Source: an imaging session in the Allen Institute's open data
# Interneurons in visual cortex hold the pattern of a motionless image

A striped pattern that stands still for many seconds should be a poor stimulus for the visual cortex, which responds best to change. Inhibitory neurons, known for broad tuning, seem especially unlikely to report its details. Yet in this mouse more than half of the inhibitory neurons imaged in primary visual cortex distinguished two gratings of the same orientation that apparently differed only in which bars were black and which were white. The population kept that distinction for as long as the grating stayed on the screen.

Halfway through the hour the mouse largely stopped moving and working for water. This uncovered a second feature of the circuit. A group of interneurons concentrated near the cortical surface, mostly quiet until then, became active during nearly every long stretch of stillness, building up over some 15 seconds. The visual pattern persisted through both halves.

## The circuit and the experiment

Cortical interneurons release GABA and control when nearby excitatory cells fire. From other work, parvalbumin cells mainly inhibit cell bodies, somatostatin cells inhibit dendrites, and VIP cells inhibit other interneurons. Layer 1, just under the surface, has its own types, including neurogliaform cells, which deliver slow inhibition to the uppermost dendrites.

Here all inhibitory classes were targeted with the calcium indicator jGCaMP8s, so the subtype of any one cell is unknown. Eight planes, each 400 µm wide, were imaged about 11 times a second at depths from 42 to 298 µm, roughly from layer 1 to the bottom of layer 2/3. They held 565 cell bodies, counting cells seen in two planes once. Activity is given as ΔF/F, the percentage rise in fluorescence above a cell's baseline.

The mouse, a female nearly five months old, was head-fixed on a running wheel at the first stage of a change-detection task in which water must be earned. A static grating filled the screen and switched orientation by a right angle 350 times, typically every 8.6 s, with no blank between. A lick within a second of the switch earned water. The mouse earned it on only 60 of 330 scored changes, but never licked in the response window of 47 sham changes. The other 20 switches came with free water.

There were four gratings, labelled 0°, 90°, 180° and 270°. In the published protocol a black–white edge always lies at the centre of the screen (Groblewski and colleagues, 2020), so a half-turn keeps the orientation and swaps black for white. I call such a pair twins. That the twins are contrast reversals is inferred from the protocol, because the images were not available. Nothing in the task required telling them apart.

## 1. Most interneurons distinguish a grating from its twin

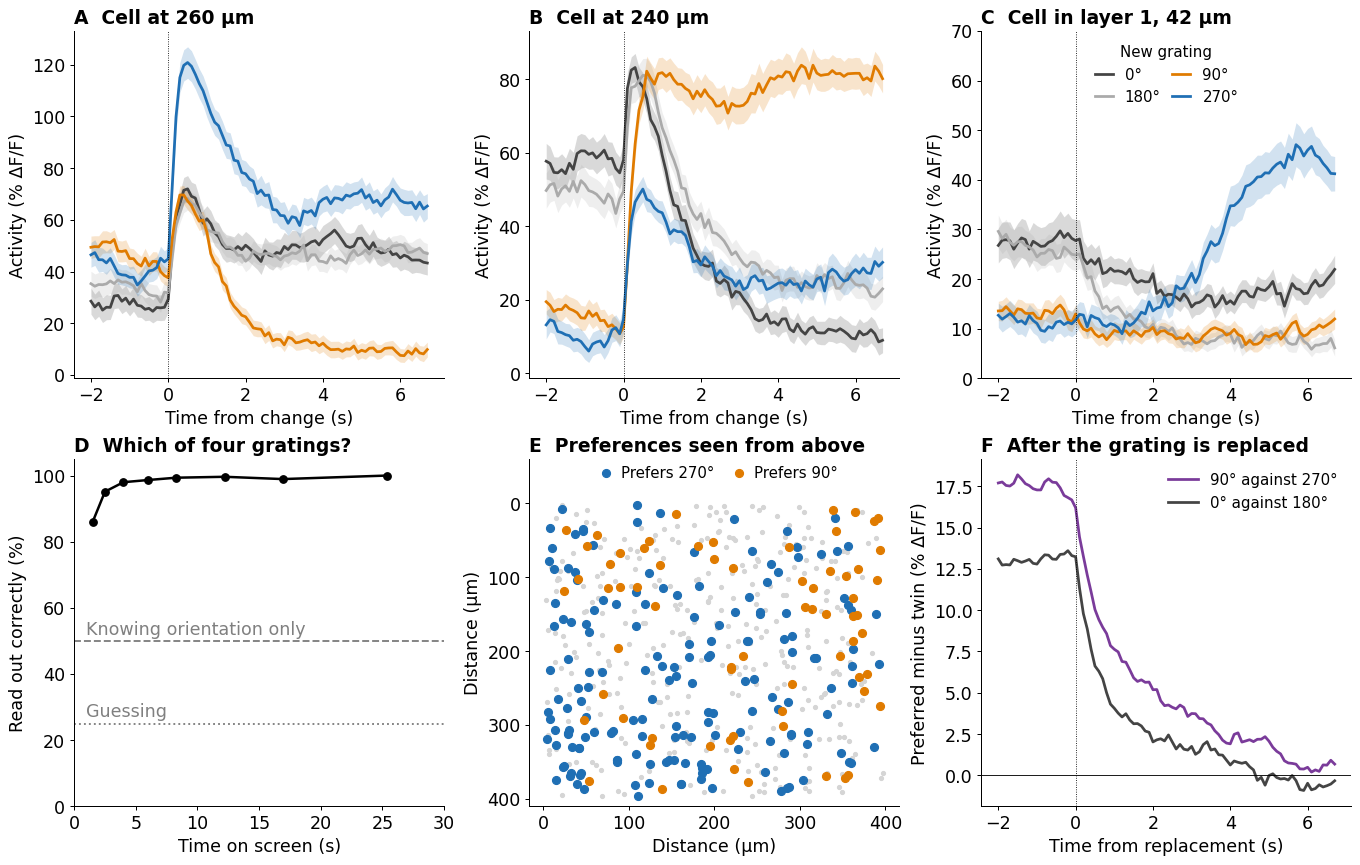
*A–C: three strongly selective cells. Activity before time zero reflects the previous grating. Shading in all figures is the standard error. D: accuracy of reading the grating from one second of population activity, omitting the first second. E: cells from all depths, with unselective cells in grey. F: the difference between twins fades after a switch.*

Between 3 and 6.7 s after a switch, 319 of the 565 cells (56%) responded differently to the members of at least one twin pair. With the grating labels shifted out of register, about 1% did. The median selective cell differed by 13% ΔF/F between 90° and 270°, and by about 10% between 0° and 180°. These are large differences, given that the average cell's activity over the same period was about 16%.

Swapping black for white altered the population about as much as rotating the bars. Twins differed by 9% and 13% ΔF/F per cell (root mean square), and perpendicular gratings by 10–12%. Together the cells identified which of the four gratings was present on 99% of held-out trials, where orientation alone would allow about 50%. The 64 cells at 42 µm reached 80% by themselves. Orientation also left a shared bias: mean activity was 18% for the 90°/270° pair and 14% for the other.

Body movement does not explain the preferences. Wheel motion and licking identified the grating on 25% of trials, which is chance, and 315 of the 319 cells stayed selective after allowing for movement, reward and time in the session. Nor does the glow of the surrounding axons and dendrites, called neuropil: discounting it left 320 selective cells. No eye record was available, so pupil or gaze differences between twins could contribute.

The probable mechanism is an imbalance between inputs signalling light and dark. A cell whose receptive field falls mostly on a dark bar in one grating faces a light bar in the twin. Other work shows that mouse visual cortex is divided into patches dominated by light or dark responses (Tring and colleagues, 2022), so pooling nearby inputs need not cancel the two. These interneurons may therefore be reporting local brightness or the position of an edge. Four gratings cannot separate those possibilities.

## 2. The pattern lasts as long as the image does

The standing pattern needed about a second to replace its predecessor, and then did not fade over ordinary viewing times. It identified the grating in 86% of one-second samples taken 1–2 s after a switch, 98% at 3–7 s, and 99% beyond 15 s, a duration reached by 32 ordinary presentations.

One accident extended the test. At about 32 minutes the mouse touched the spout 196 times in 100 s while jiggling the wheel without advancing, which suggests grooming. The touches kept postponing the next switch, and one grating stayed up for 117 s. The interneurons reported it correctly in 116 of those 117 seconds. The signal weakened from 1.3 times its usual strength to about 0.4 times, then recovered to about 0.8, so the mouse's changing state could be responsible as well as adaptation.

The two pairs built up at different speeds. The difference between 0° and 180° reached half its final size in 0.5 s, about as fast as it later decayed. That between 90° and 270° took about 2 s, rising from 4% ΔF/F in the second half-second to 21% at 6 s. This is nearly three times slower than its decay, so accumulating calcium is probably only part of the explanation. Some cells seem to start late, like the layer 1 cell in panel C, which waited about 2 s.

When the grating was replaced, the difference halved within 0.5–0.8 s, and the difference in firing estimated from the fluorescence disappeared within the first half-second. A faint trace of the previous twin was still readable 6 s later (87% correct for one pair, 67% for the other), though lingering calcium or adaptation could account for that. The pattern thus behaves like a response to continuing input more than like a memory. Sustained signals from the retina and thalamus could supply it, as could small eye movements that refresh the image.

## 3. Neighbours often disagree, on top of a shallow map

Of the 236 cells that distinguished 90° from 270°, 169 preferred 270°. The balance shifted across the field. In the third nearest one corner, 85% of selective cells preferred 270°, and in the opposite third 53% did. The gradient ran the same way in all six planes from 140 µm down, but was not detectable in the top two. The cortical map of visual space could produce it, if the two corners look at different parts of a stripe.

Position nevertheless explained only 7% of the variation in this preference among cell bodies, against 45% in the surrounding neuropil. For 0° against 180° it explained just 2% among cell bodies. Selective cells within 50 µm of each other shared a preference 64% of the time, little more than the 59% for any two. Opposite preferences side by side also argue against stray light from the screen, which would push neighbours the same way.

Each interneuron may therefore draw on its own sample of inputs, although the mixing of subtypes could add to the disagreement. That fits the finding that parvalbumin cells, although broadly tuned, differ from their neighbours and connect most strongly with excitatory cells that respond as they do (Znamenskiy and colleagues, 2024). My guess is that the standing inhibition seen here balances a matching standing excitation. Excitatory cells were not recorded.

## 4. The burst at a change belongs mainly to deeper cells

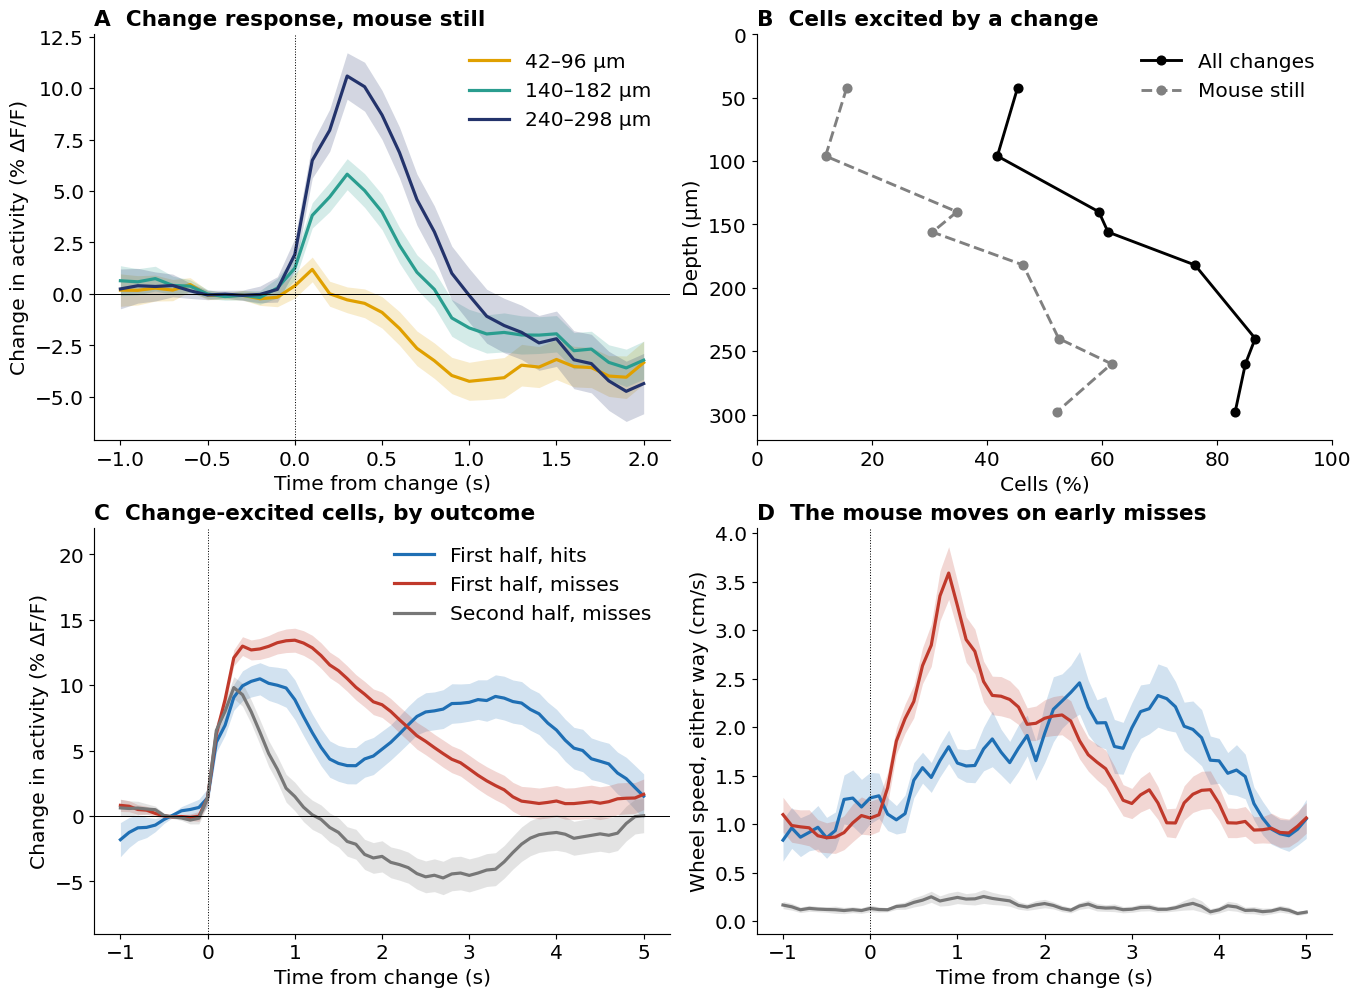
*A, B: the response to a switch at different depths. C, D: cell activity and wheel motion on hits and misses, before and after the mouse settled.*

Each switch also set off a brief burst, which excited 388 cells (69%), or about half with neuropil subtracted more strictly. Sham changes excited none. The burst began within 0.1 s and, in the still mouse, peaked at 0.3 s and had fallen by half at 0.7 s. Activity then dipped about 4% ΔF/F below its starting level at 2–3 s. In windows of equal length, 16% of cells distinguished twins during the burst and 50% six seconds later. Even so, the burst's own pattern identified the grating on 92% of trials.

The burst grew steeply with depth. It excited 44% of cells at 42–96 µm and 85% at 240–298 µm. On 94 switches during which the mouse stayed still, the average response was 0.1% ΔF/F in the top planes, 4.8% in the middle ones and 8.8% in the deepest. The superficial cells were not simply harder to see. Their signal-to-noise ratio matched that of deep cells, they rose by 13% when the mouse began to move, and 46% of them distinguished twins. Their flat average hides a mixture: in the still mouse about 15% were excited, while a fifth dimmed over the next second, even in uncorrected fluorescence.

The likely reason for the depth gradient is anatomical. From other work, deeper interneurons lie closer to the input arriving through layer 4 and include more parvalbumin cells, which provide fast feedforward inhibition.

## 5. The burst persists when the mouse fails to lick

In the first half of the session the mouse caught 26% of changes, and in the second half 8%. The burst did not follow this decline. Over its first 0.3 s, responsive cells rose by 6.3% ΔF/F on first-half hits, 7.6% on first-half misses and 7.3% on second-half misses, though by about 10% on the 12 second-half hits. In the first half, the small excess on misses widened over the next second. Its early part vanished after allowing for wheel motion and prior activity. Neither the early burst nor the activity just before the switch reliably predicted a hit.

The wheel shows that many misses were not failures to see. On 67 first-half misses that began with the mouse stationary, it moved within 1.5 s on 65 (97%), typically starting at about 0.3 s. At comparable moments without a switch it moved 33% of the time. In the second half this reaction nearly vanished, occurring on 8 of 108 such misses, while the cortical burst remained.

This novice mouse thus first answered changes with its legs more reliably than with its tongue, and later mostly did not answer. Since the interneurons registered the change throughout, the failure probably lay downstream, in linking a seen change to a lick and in the motivation to act.

## 6. Superficial rest cells switch on slowly during stillness

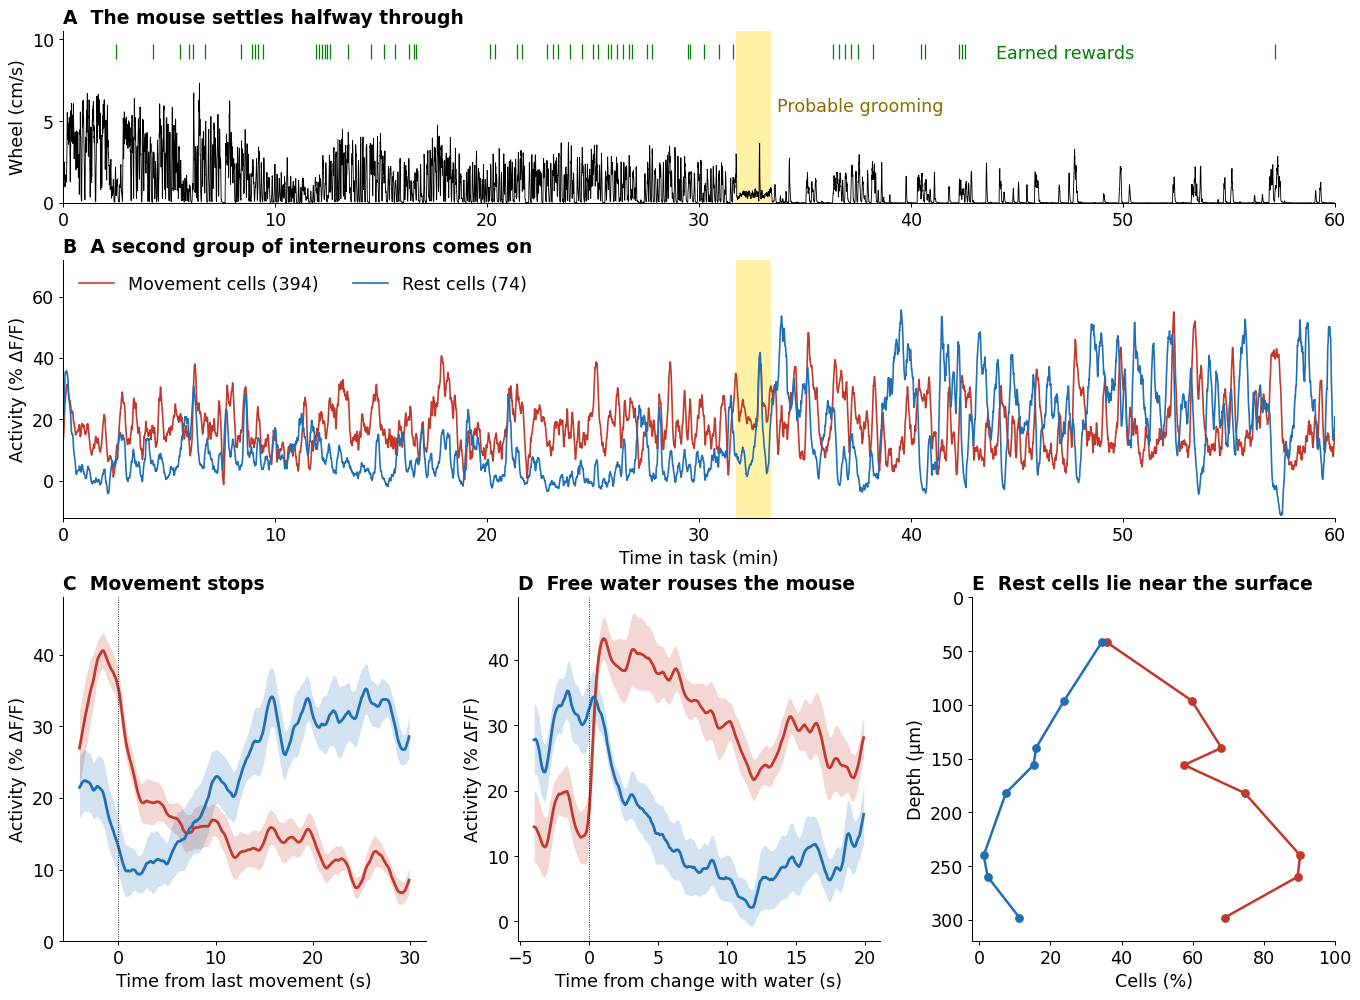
*A, B: wheel motion and two groups of interneurons across the hour. C: 16 pauses lasting over 30 s. D: 11 free rewards in the second half. E: each group's share of the cells at each depth.*

Before the probable grooming bout the mouse moved 56% of the time, in short shuffles averaging about 2 cm/s. Afterwards it moved 16% of the time. In that second half, 394 cells (70%) were more active during movement than stillness, averaging 35% against 12% ΔF/F. This is expected, since locomotion excites all three major interneuron classes when a visual stimulus is present (Pakan and colleagues, 2016). Movement also appeared to amplify the standing pattern. The difference between twins was 20% ΔF/F with movement and 12% without for one pair, and, less certainly, 16% and 10% for the other.

At the other end of a continuum, 74 cells (13%) did the opposite. These rest cells averaged 7% ΔF/F in the restless first half and 28% during later stillness. They made up 34% of the cells at 42 µm but only 5% at 240–298 µm. They were also less visual: 38% joined the burst at a change, against 75% of movement cells.

Rest cells were not a mirror image of the wheel. When movement stopped, movement cells fell halfway in 1.6 s. On average, rest cells stayed low for about 5 s, reached halfway at about 10 s and levelled off at around 15 s, tripling from 10% to 31% ΔF/F. They rose in 15 of 16 long pauses, with clear rises reaching halfway after anything from 5 to 13 s. In the first second of a spontaneous movement their activity barely changed. When free water roused the mouse, they fell from 30% to 10% within 4–10 s, declining on 10 of 11 occasions, while movement cells rose from 15% to 35%.

Drifting focus is an unlikely explanation, because the activity reversed again and again. The same cells also rose, from 2% to about 13%, in the eight first-half pauses that lasted over 8 s. Tissue shifts or blood flow are also unlikely causes. During long pauses, rest cells brightened about eight times as much as their surroundings, and their rapid fluctuations grew too. And in 82% of rest cells the uncorrected fluorescence fell with movement, while on average the neuropil around them brightened.

The slow rise suggests that these cells follow declining arousal, perhaps as acetylcholine or noradrenaline wanes, or as inhibition from movement cells wears off. Without a pupil record this remains a guess. Bugeon and colleagues (2022) found that a neurogliaform subtype and a putative layer 1 VIP type fire most in resting, synchronised states, and both are candidates. They also found parvalbumin basket cells to favour rest, which would predict more deep rest cells than appeared here. The constant grating may account for the difference.

## 7. Activity is dense, and both groups share brief surges

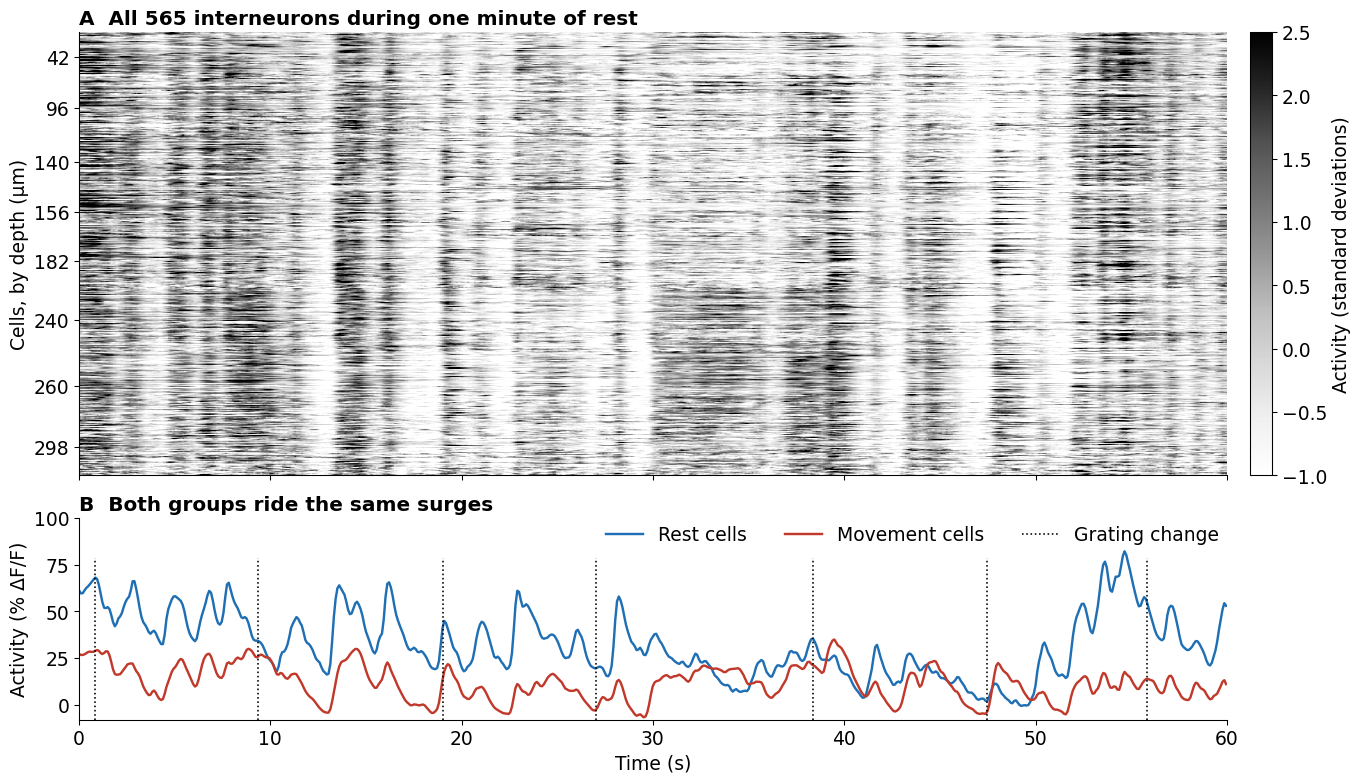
*One minute with the wheel still and no licking. Dark vertical bands are surges shared across depths. Most do not coincide with a grating change.*

These interneurons were far from sparse. The median cell was detectably above its baseline roughly a third of the time, and only 6 of 565 had the strongly skewed activity that marks rare, large events on a silent background.

Much of the fluctuation was shared. In 12 minutes of sustained rest, away from grating changes, the population produced 212 surges of at least 8% ΔF/F, about 18 a minute. A typical surge lasted 1.1 s at half height, raised mean activity by about 15% ΔF/F and involved a rise in three-quarters of the cells. The middle half of the intervals between surges ran from 2.1 to 4.1 s, with no fixed rhythm. Cells shifted in time relative to one another produced no surges. In 91% of cells the cell body brightened more than its surroundings, so neuropil alone cannot explain them.

Rest cells and movement cells rose and fell together from second to second (correlation +0.64). They opposed each other over tens of seconds (−0.43) only as the mouse alternated between moving and resting in the second half. Within rest that opposition vanished (−0.05), which favours opposite responses to state over mutual inhibition. Surges were about half as frequent in the restless half, but the average correlation between two cells was similar, 0.21 against 0.25 at rest. Common excitation from the local network probably drives the surges, although unseen movements of the face or eyes could contribute.

## What the session suggests

In this one mouse, the same inhibitory population carried signals on very different timescales. A burst lasting under a second marked each change, mostly in deeper cells. A cell-specific pattern described the image for as long as it stayed. A slow exchange between two groups followed whether the animal was active or had settled. From movement to rest in the second half, the deepest planes fell from 42% to 15% ΔF/F while layer 1 held near 20%, tilting the balance of inhibitory activity towards the surface.

If the rest cells are neurogliaform, they would keep inhibiting the uppermost dendrites, where feedback from other areas arrives, while inhibition beneath relaxes. This is a hypothesis. What the session shows directly is that the visual signal survived the change of state, somewhat weakened. Allowing for each cell's overall change in activity, the pattern from the restless half identified the grating on 97% of trials in the quiet half, when the mouse had almost stopped acting on what it saw.

